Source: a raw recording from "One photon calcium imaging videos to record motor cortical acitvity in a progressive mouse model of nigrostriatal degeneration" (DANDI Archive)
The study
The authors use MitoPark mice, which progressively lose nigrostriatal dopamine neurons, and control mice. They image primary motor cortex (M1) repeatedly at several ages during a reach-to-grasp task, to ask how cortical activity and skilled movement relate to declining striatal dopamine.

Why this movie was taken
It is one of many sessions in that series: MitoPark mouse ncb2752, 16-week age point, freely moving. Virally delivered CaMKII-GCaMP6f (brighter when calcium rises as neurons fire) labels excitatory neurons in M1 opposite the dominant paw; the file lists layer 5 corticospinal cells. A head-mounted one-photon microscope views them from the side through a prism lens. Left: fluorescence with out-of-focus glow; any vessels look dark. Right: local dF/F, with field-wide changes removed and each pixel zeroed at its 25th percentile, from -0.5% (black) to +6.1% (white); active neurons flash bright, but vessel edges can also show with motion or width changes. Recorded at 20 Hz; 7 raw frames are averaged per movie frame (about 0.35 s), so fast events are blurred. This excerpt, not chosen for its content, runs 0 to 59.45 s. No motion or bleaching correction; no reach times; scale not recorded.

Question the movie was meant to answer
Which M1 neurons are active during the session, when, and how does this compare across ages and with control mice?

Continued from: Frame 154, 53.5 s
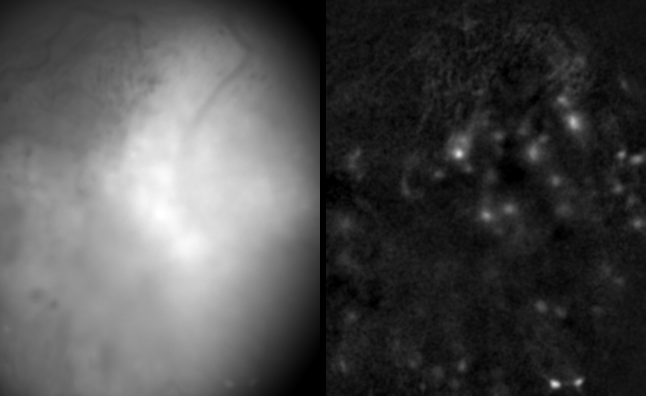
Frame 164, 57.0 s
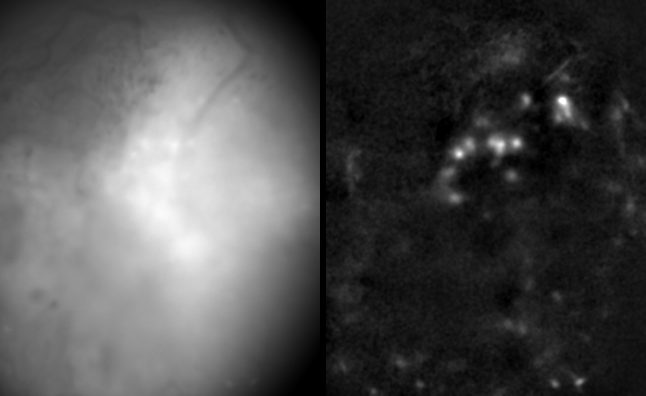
M1's excitatory neurons hand firing from the reignited set to one dominant central signal, then recruit a local arc of cells. The midfield pair swells to a peak at 54.2 s, probably from a short burst, and has fallen to about half or less by 55.3 s. The cell beside the vessel and the first central cell also dim. Meanwhile, a two-lobed signal next to that central cell appears by 54.2 s and reaches a plateau around 55.3 s; it could be two overlapping somata.

From 56.0 s its neighbours join, and the first central cell rebrightens at its original site, so the same neuron probably fires again. By 57.0 s the arc includes several distinct somata. Beside the vessel, the strongest cell rises where only a weak spot lay at 53.5 s, a different neuron from the one active then but at the site that was brightest near 5.6 s, so probably that neuron returning. Recurrent or shared thalamic drive could recruit these groups together. Fading relief texture means refocusing may sharpen them, but sideways shift is too small to create rises this large.

The two lower-edge spots dim unequally, as expected for separate cells.

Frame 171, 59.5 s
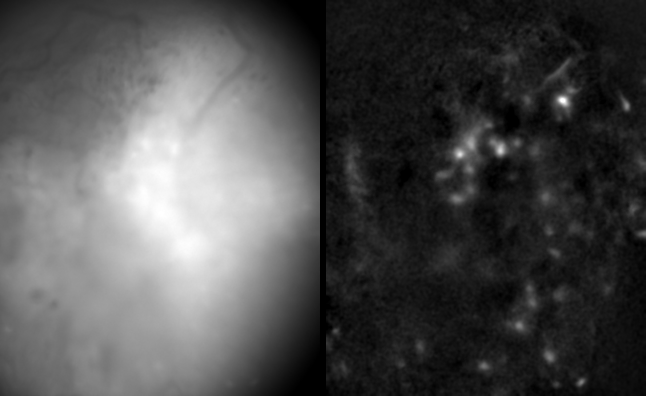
M1's excitatory neurons let the local arc wind down member by member while firing spreads to dimmer, scattered cells in the midfield and lower field. The arc's two-lobed central signal and its lowest cell strengthen until about 57.7–58.1 s and then fade. The spot inside the arc is already weak by 57.7 s, so these neighbours probably share excitation without a common end to their firing. The cell beside the vessel keeps a bright core as its lower lobe dims, probably through repeated firing beside a second cell or process that falls silent. A slender source near the field edge also builds and peaks near 58.4 s.

From 58.8 s midfield spots appear. By 59.5 s a lower chain has joined them, and haze with small new spots fills in beside the arc, probably neuropil or out-of-focus somata. Branching lines flare at 58.1 s and the vessel streak sharpens later, so tissue shift or refocusing could reveal some of these weak signals. The arc's main cells hold their positions, and their changes far exceed what the small sideways shift can produce, favouring real calcium changes there. Without reach times, this turnover cannot be assigned to movement or dopamine loss.

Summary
M1 excitatory neurons integrate thalamic, premotor and local input. When they fire, calcium enters and GCaMP6f brightens. Here, small, partly overlapping groups take turns firing, and the whole population never lights together. Sparse firing at the start gives way to overlapping recruitment by 4.9–5.6 s and a new set by 11.9 s. After a trough near 14 s, a clustered group is strong from 14.7 s. One large round soma rises from about 18.5 s, sits at the display ceiling from 20.3 to about 26 s and fades by about 30 s, so it probably fires repeatedly. Another neuron bursts at 29.4 s, halves within a second, and fires again at the same site near 33.6 s. After a quiet moment near 30 s, recruitment widens to 34.3 s; at 37–39 s three separated cells dominate, and strong activity is broadest at 40.2–40.6 s. An abrupt midfield burst follows at 42.3 s. The deepest lull is near 52.5 s; a local arc forms by 57.0 s and partly winds down by 59.5 s. Many cells return: a vessel-side cell is bright near 5.6, 49 and 57 s, and a lower cell near 10, 37 and 47 s. Shifting synaptic drive and inhibition probably shape this turnover, but neither is measured.

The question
The movie answers the question partly. It shows when many neuron-like sources in M1 are active: the 15.0, 29.4, 42.3 and 59.5 s frames show largely different sets. Raw fluorescence is not an independent check, because dF/F is computed from it. Stronger support is that soma-sized sources keep their positions while the field moves sideways by less than half a pixel, which predicts changes under 1% against 4–6% or more in the main cells. Focus shifts cannot be measured, so weak signals, vessel edges and branching lines remain ambiguous. The bright lower-edge spots are several separate cells that take turns. The sources cannot be confirmed as corticospinal cells, and identity is uncertain where somata overlap. One-minute excerpts from this mouse at 14 weeks and from a control mouse at 16 weeks also show sparse, changing groups with lulls, so turnover alone is not a sign of dopamine loss. Without reach times, and with one excerpt each, movement coding or an effect of age or dopamine loss cannot be judged.

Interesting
1. Neurons differ in how long they stay active: the round soma is at the display ceiling for about six seconds, whereas the 29.4 s burst halves within about one. This could reflect persistent drive, intrinsic excitability or calcium handling. I am fairly sure of the difference, not its cause. Motion-corrected traces across many events, then cell-type labelling and electrophysiology, would test it.

2. Local groups such as the 57.0 s arc suggest that neighbours are recruited together, but they stop separately. Over the whole clip, correlation is modest for sources about a soma apart (mean 0.28), where overlap and scattered light can create it, and near zero beyond about twice that. My confidence in local shared input is therefore low. Source separation and two-photon imaging would test it.

3. The number of active sources rises and falls together more than expected if each fired independently, with few strong cells near 14, 30 and 52.5 s and renewed recruitment of partly different cells after each. The lulls could mark changes in behaviour or network state. I am moderately sure of the shared fluctuation, which the control excerpt also shows, but not of its cause. Synchronised behavioural video, head accelerometry and whole-session analysis would test it.

